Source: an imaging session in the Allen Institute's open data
# The excitatory cells that fire between the pictures

A mouse watches a familiar picture flash again and again. Now and then a flash is left out, and most excitatory neurons in its visual cortex stay quiet. In this animal a small group did the opposite. Their average firing rose in the gray intervals, was cut off by each picture, and climbed far higher when the picture failed to come. They made up 4% of the recorded cells and produced two thirds of the activity during a missing flash. Such behaviour is best known from a class of inhibitory interneuron.

Most of these cells lay about 275 µm below the surface, a depth that also carried a strong signal whenever the picture changed. Cells only 100 µm higher took little notice of changes, and many of them fired after the picture had gone. The contrast appeared in both of the visual areas recorded.

## The circuit and the experiment

Primary visual cortex (V1) receives signals from the eye through the thalamus, chiefly in layer 4, and passes them up to layers 2 and 3. Excitatory cells there project to higher visual areas, including the neighbouring lateromedial area (LM). Local interneurons control this traffic. Somatostatin cells inhibit the excitatory cells, and VIP cells, named for a peptide they contain, inhibit the somatostatin cells.

The mouse was a 139-day-old female from the Allen Institute's Visual Behavior project. Her excitatory neurons made the calcium indicator GCaMP6f, which brightens when a cell fires. A two-photon microscope followed 718 cells about 11 times a second, 405 in V1 and 313 in LM. Of these, 411 lay at 175 µm, within layer 2/3, and are called upper cells here. Another 246 lay at 275 µm, probably near the border with layer 4, and are called deep cells. The remainder were 51 cells at 75 µm in LM and 10 at 375 µm in V1.

For an hour, one of eight natural pictures flashed for a quarter of a second, with half a second of gray between flashes. The mouse, head-fixed but free to run on a wheel, earned water by licking within 0.75 s of a change of picture. Premature licks postponed the change. On 178 occasions a repeat was omitted. She knew the pictures from 34 earlier sessions and had met omissions in four. Five minutes of gray screen came before and after the task, and a repeated 30-second film ended the session.

The first wave of picture-specific activity reached half its peak 80 to 140 ms after a new picture appeared, as expected of visual cortex. Activity below means calcium events, the abrupt rises that mostly reflect bursts of spikes. All measurements come from this one session.

## 1. A few excitatory cells are silenced by pictures and climb in their absence

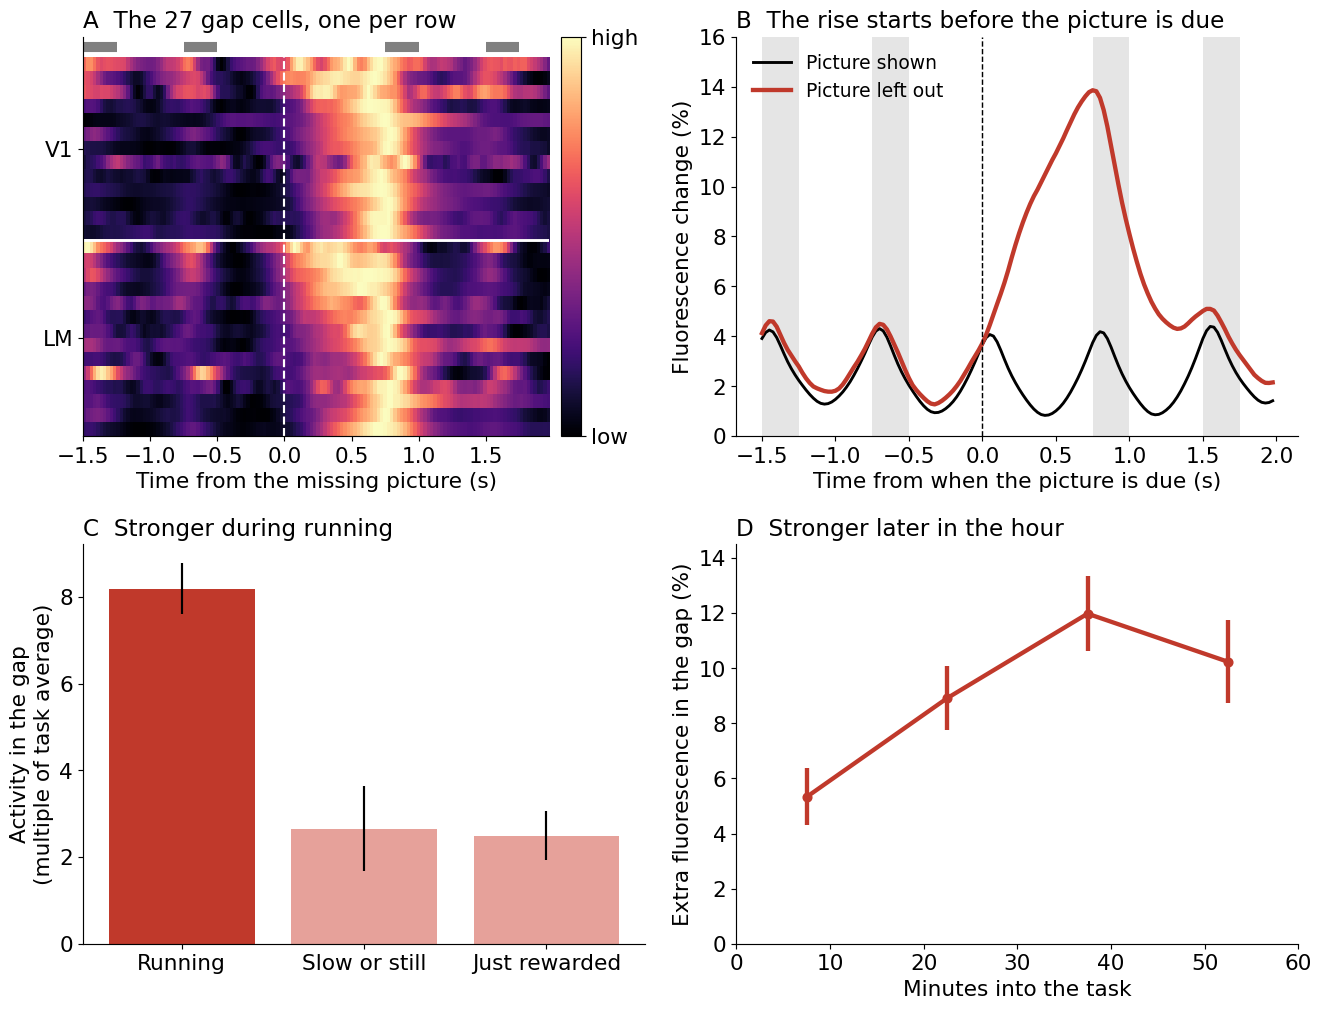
Twenty-seven cells, 13 in V1 and 14 in LM, were reliably more active during an omission than at the same point in the preceding flash cycle. I will call them gap cells (panel A; gray bars and bands mark pictures). Together they raised their activity about tenfold, while that of all other cells roughly halved. Cells picked out on half of the omissions responded about as strongly on the other half. The signal belonged to the cells themselves: their fluorescence rose by 9%, while the surrounding mesh of axons and dendrites, the neuropil, brightened by less than 0.5%. Running speed and brain position barely changed.

Their timing argues against a simple alarm for a missing picture. Gap cells started to climb about a quarter of a second before each picture was due, and 21 of the 27 showed this clearly in ordinary cycles. When the picture arrived, their firing collapsed within 0.2 s. When it did not, their combined firing climbed for another 0.3 s and then stayed high until the next picture. Their fluorescence, which accumulates over successive spikes, rose throughout (panel B).

The typical gap cell fired on only 17% of omissions, and five cells supplied half of the group's signal. A typical omission recruited four gap cells, however, and 93% recruited at least one. They made up 8% of deep cells and 1.5% of upper cells. Much of that difference may reflect the greater activity of deep cells: among cells with more than two events a minute the shares were 15% and 7%, too close to separate from chance.

In the same task, VIP interneurons ramp up between familiar pictures and through omissions, whereas ramping is rare among excitatory cells (Garrett and colleagues, eLife, 2020). Electrical recordings also show visual cortical firing that ramps through an omission with no step at the expected time (Nitzan and Buzsáki, Science Advances, 2025). The probable mechanism here is that each picture recruits inhibition that holds gap cells down, and that they escape as it fades. Ramping VIP cells could help by suppressing somatostatin cells. No interneurons were recorded, so this remains an inference.

## 2. The gap signal follows the animal's state and says little about the missing picture

Gap cells responded three times as strongly when the mouse was running. Omissions drove them to 8.2 times their task average at speeds above 15 cm/s, and to 2.7 times on the 19 slower occasions, when she was usually also licking (panel C). Running gave no such boost to the picture responses of other deep cells. Pupil size explained nothing further once running and time in the session were allowed for.

The gap response also doubled over the hour, from 5% extra fluorescence in the first quarter to 10–12% in the second half (panel D). Other cells' responses to repeated pictures grew too, by about 40%, so a general drift in arousal or in the recording may account for much of this. Gap cells in V1 and LM rose and fell together from one omission to the next. The correlation was 0.45, or 0.28 with running, reward and time taken into account.

There was no sign that the cortex filled in the missing picture. Ordinary picture-selective cells fired no more when their favourite was omitted than when another was. Up to ten gap cells, depending on the measure, did vary with the picture, and the group identified it on about a quarter of omissions, twice chance. The missing picture was always the one just seen, so an aftereffect would suffice.

Plain gray was enough to activate gap cells. In the five blank minutes after the task, the typical one was twice as active as during the task. Yet the absence of pictures is not the full explanation. Omissions late in the task drove these cells 2.5 times harder than that steady gray did, and in the gray before the task the typical one ran at only about half its task level. A rebound after each picture may add to a slower change in excitability. VIP activity is known to rise with locomotion (Millman and colleagues, eLife, 2020), which fits the effect of running. Whether any rebound is tuned to the learned rhythm cannot be decided, because the rhythm never varied.

## 3. Deep cells announce a change, and upper cells hardly do

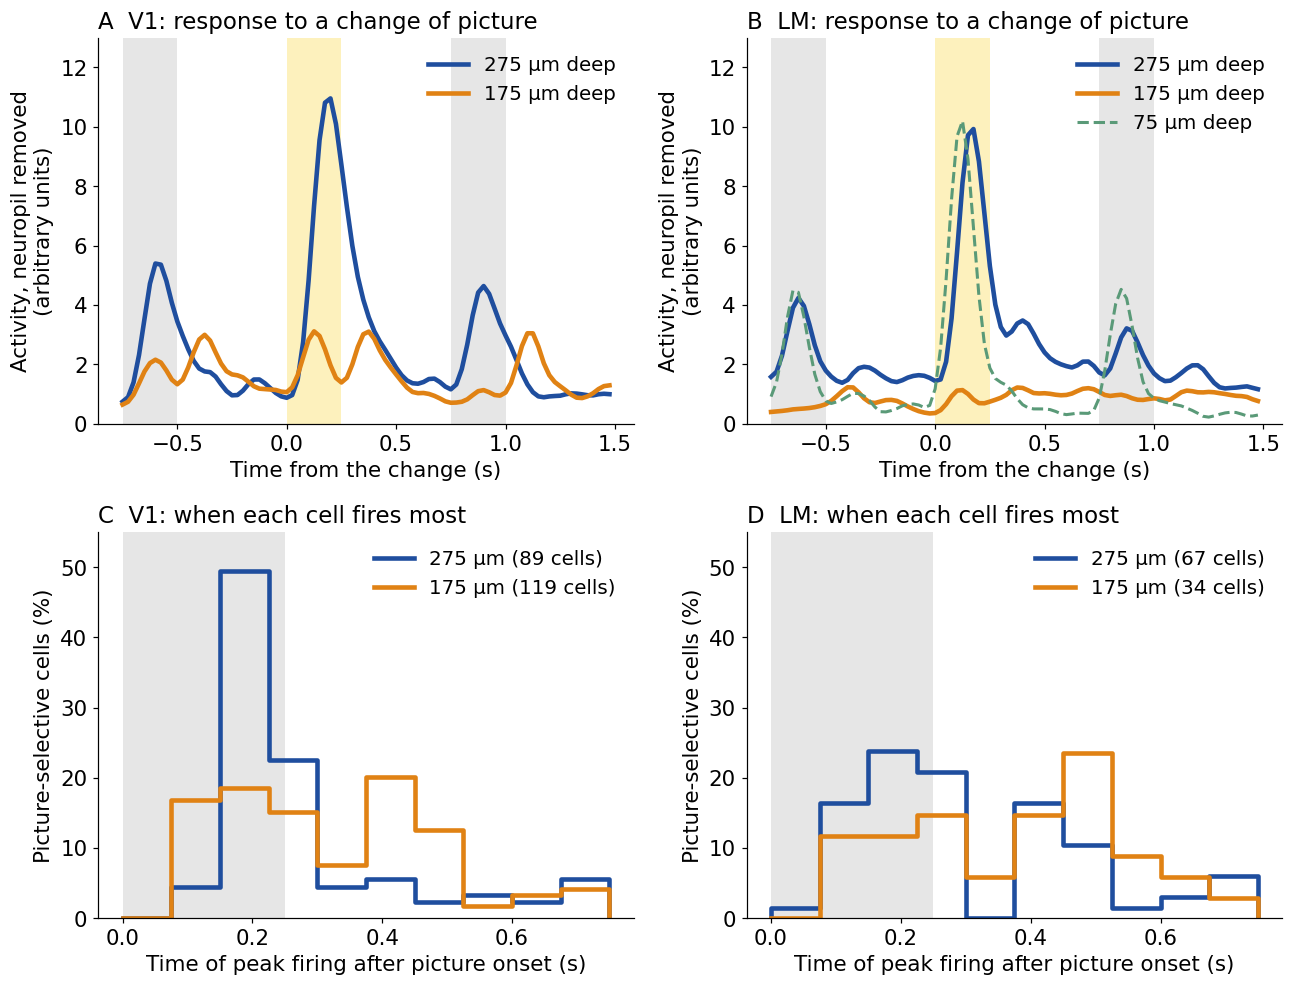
A change of picture brightened the deep neuropil by 6–7%, and that light leaks into the cells' signals. With it removed, and gap cells left aside, deep V1 cells responded twice as strongly to a changed picture as to a repeated one. Upper V1 cells responded only 1.2 times as strongly (panel A; yellow marks the changed picture). LM showed the same split, with 2.0 against 1.3 (panel B). Cell by cell, 11% of deep cells and 1% of upper cells clearly preferred changes.

The difference mattered for what could be read from the population. On held-out trials, 100 deep cells distinguished a change from a repeat 74% of the time in V1 and 79% in LM. The same number of upper cells managed 56% and 57%, where guessing gives 50%.

Upper cells were not just too quiet to show the effect. Among well-active, picture-selective cells the ratios were still 1.8 and 1.2. The split also held on trials where the mouse kept running and earned nothing, and for upper cells lying well clear of any deep cell whose light could have mixed with theirs. It was not a smooth gradient, though. The small sample at 75 µm in LM preferred changes as strongly as deep cells did, with five cells supplying 70% of that excess.

Deep cells adapted in a single step. When no reward followed, the second flash of a picture already evoked only half of the first response, and further repeats changed little. The extra gray of an omission restored a tenth of the loss at most. Fast, picture-specific depression of input synapses could behave in this way, and network models built on such depression resemble mice in this task (Hu and colleagues, PLoS Computational Biology, 2021).

The puzzle is why upper cells do not inherit the effect from below. The neuropil around them did prefer changes, by two- to threefold. My guess is that a new picture brings them extra excitation and extra inhibition in nearly equal measure.

## 4. Many upper cells report the picture after it has gone

Nearly half of all cells, 339 of 718, clearly discriminated among the eight pictures. Among these, deep V1 cells mostly fired in one volley about 0.2 s after picture onset. Upper V1 cells spread their peaks over half a second (panel C). Of the selective upper cells, 46% peaked well after the screen had returned to gray, typically 0.43 s after onset, compared with 21% of deep ones. LM leaned the same way, 59% against 37%, although there the difference could be chance (panel D). Timing was a stable trait: nine cells in ten kept their early or late character across separate sets of flashes.

The late firing carried real information. The upper V1 population identified which picture was being repeated on 59% of flashes from its first 0.3 s of activity, and on 78% when the next 0.3 s was included. Chance is about one in eight. Deep V1 cells gained nothing from the extra time, going from 68% to 69%. Cell for cell, the deep population was still the more informative.

Late cells are probably responding to the picture's disappearance, which reverses every local change in brightness made by its onset. Slow recurrent excitation is another possibility, and flashes of one fixed length cannot separate the two. Layer 2/3 cells are known to vary in structure and function with depth (Weiler and colleagues, Cerebral Cortex, 2022). Here that variation means that the gray interval is far from empty. Late cells occupy its first half with a trace of the last picture, and gap cells take over in the second.

## 5. The cortex registers the changes that the mouse misses

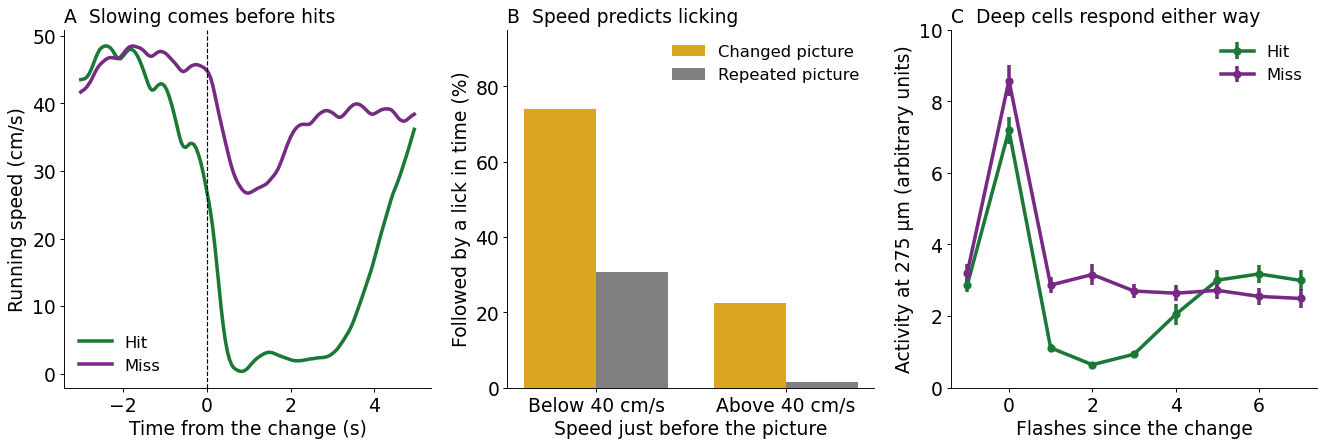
The mouse licked in time on only 113 of 239 changes. Her visual cortex did much better. A readout of all cells, neuropil light included, flagged 88% of the changes she caught and 88% of those she missed, while wrongly flagging 7% of repeats. Deep V1 responses were actually 22% smaller on hits, a difference that was no longer reliable once running speed was considered. Deep LM responses did not differ.

Her running predicted much of the shortfall. She averaged 32 cm/s and worked in cycles of sprinting, braking and licking, with a bout of licks about every six seconds. On hits she was already slowing before the picture changed, perhaps in readiness to lick (panel A). She caught 74% of changes that found her below 40 cm/s and 23% of those that found her faster. At the lower speeds she also licked at 31% of unchanged pictures (panel B). A third of her high-speed misses were followed by a lick that came up to 0.75 s too late, against 7% after comparable repeats. Many misses therefore look like changes that she saw but answered too slowly.

Gap cells in LM, but not V1, were about twice as active just before premature licks. Running accounted for about half of this, and with speed allowed for they did not predict hits. The decision to act probably arises beyond the cells recorded here.

The large difference between hits and misses came afterwards (panel C). For about three flashes, while the mouse drank, deep cells responded to pictures at less than half their usual strength. Standing still may contribute: unrewarded stops, which were much briefer, left responses at about three quarters of their running level. Her pupil was about 11% smaller in area during drinking than during those stops. A brief fall in arousal is a plausible mechanism, although reward, sustained licking and prolonged stillness cannot be told apart.

## 6. Cells that ignore the task are ready to respond to something else

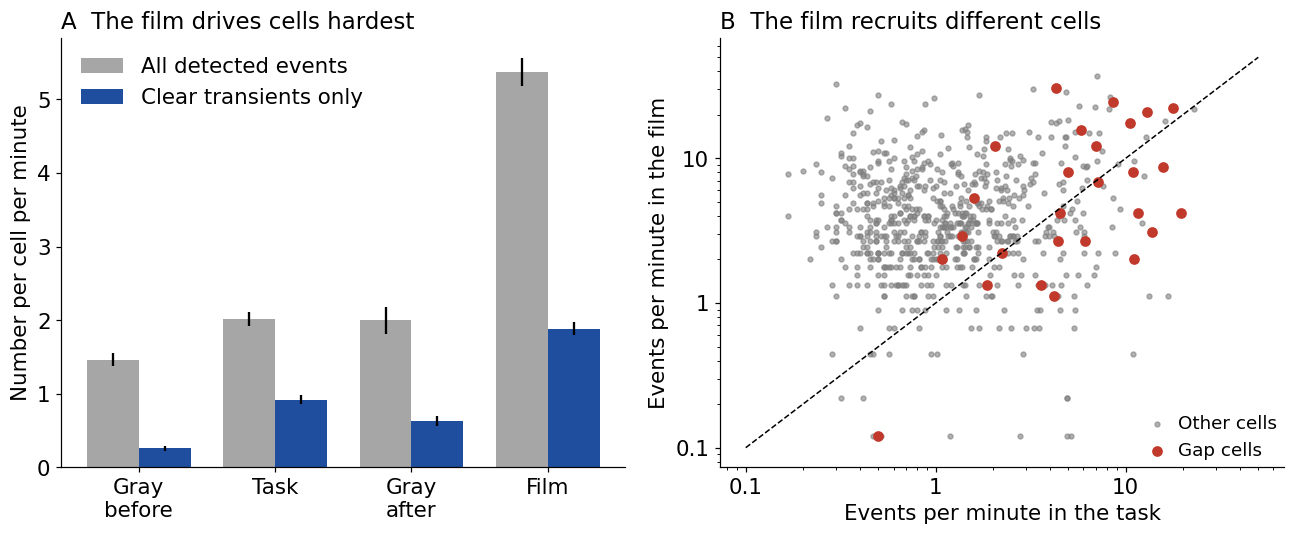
The task engaged this cortex very sparsely. The median cell produced about one event a minute. A repeated flash activated 2% of cells and a change 4%, and the busiest tenth of the cells supplied 55% of all activity. Even a selective cell typically answered only 8% of the flashes of its favourite picture. Clear calcium transients were large and brief, typically doubling a cell's fluorescence and lasting a third of a second at half height. The largest one in a hundred raised it about sevenfold or more.

Averaged over all cells, the task produced 2.0 events a minute. The blank screen produced 1.5 before it and 2.0 after it. These counts include small events near the noise. Clear transients came 0.9 times a minute in the task, against 0.3 before and 0.6 after, so the pictures did raise the total (panel A).

The film raised the rate to 5.4 events a minute and doubled the clear transients. Of all cells, 84% produced more events than in the task. The film came last, when the pupil was widest, but the increase held at matched running speed and at matched pupil size. A cell's activity in the task said almost nothing about its activity in the film (panel B). The rank correlation was 0.06, compared with 0.83 between the two halves of the task. The 120 quietest cells went from 0.4 to 5.4 events a minute, matching the population average. The film drove repeatable responses in 55% of picture-selective cells and in 55% of the rest.

Silence during the task therefore reflects the stimuli more than any fixed property of these cells. A film offers motion and far more patterns than eight stills, and narrowly tuned cells have more chances to meet their trigger. Long familiarity is also known to reduce responses to these pictures (Garrett and colleagues, 2020). One caution is that cells were found by their activity, which favours those that responded to at least one part of the session.

## 7. Shared preference predicts correlation better than proximity does

Calcium events occurred almost independently in different cells. With the average effects of pictures, running and pupil removed, cells 25 to 50 µm apart had a flash-to-flash correlation of 0.011. This fell to 0.006 beyond 200 µm and was also 0.006 between depths. Picture preferences formed no map: at every distance beyond 25 µm, 13–15% of selective pairs shared a favourite, close to chance.

A V1 cell and an LM cell with the same favourite picture were correlated at 0.017, against 0.005 for pairs with different favourites. Like-tuned cells in separate areas were thus more correlated than average neighbours, but only while their favourite was being shown. Shared fluctuations in their visual input could produce this, as could connections between them.

Little of this structure survived without a stimulus. On the blank screen the mean correlation was about 0.003, with no population-wide bursts. The 1% of pairs most tightly coupled in the task kept a trace of their bond, at 0.011. Like-tuned pairs were hardly more correlated than others, before or after the task. Gap cells, too, were nearly independent on steady gray. The mouse ran through about 90% of the blank periods, which probably kept her cortex desynchronized, so a resting animal might show much more shared activity.

## What this session suggests

In this well-trained mouse, three overlapping sets of excitatory cells divided up each three-quarter-second cycle. Deep cells mostly fired early, most strongly if the picture had changed. Late cells, commonest in the upper plane, reported what had just been shown. Gap cells then climbed until the next picture stopped them, most strongly during running. The sequence appeared in both V1 and LM. It rests on one field of view per depth and area, and the inhibitory mechanisms proposed for it await direct recording.

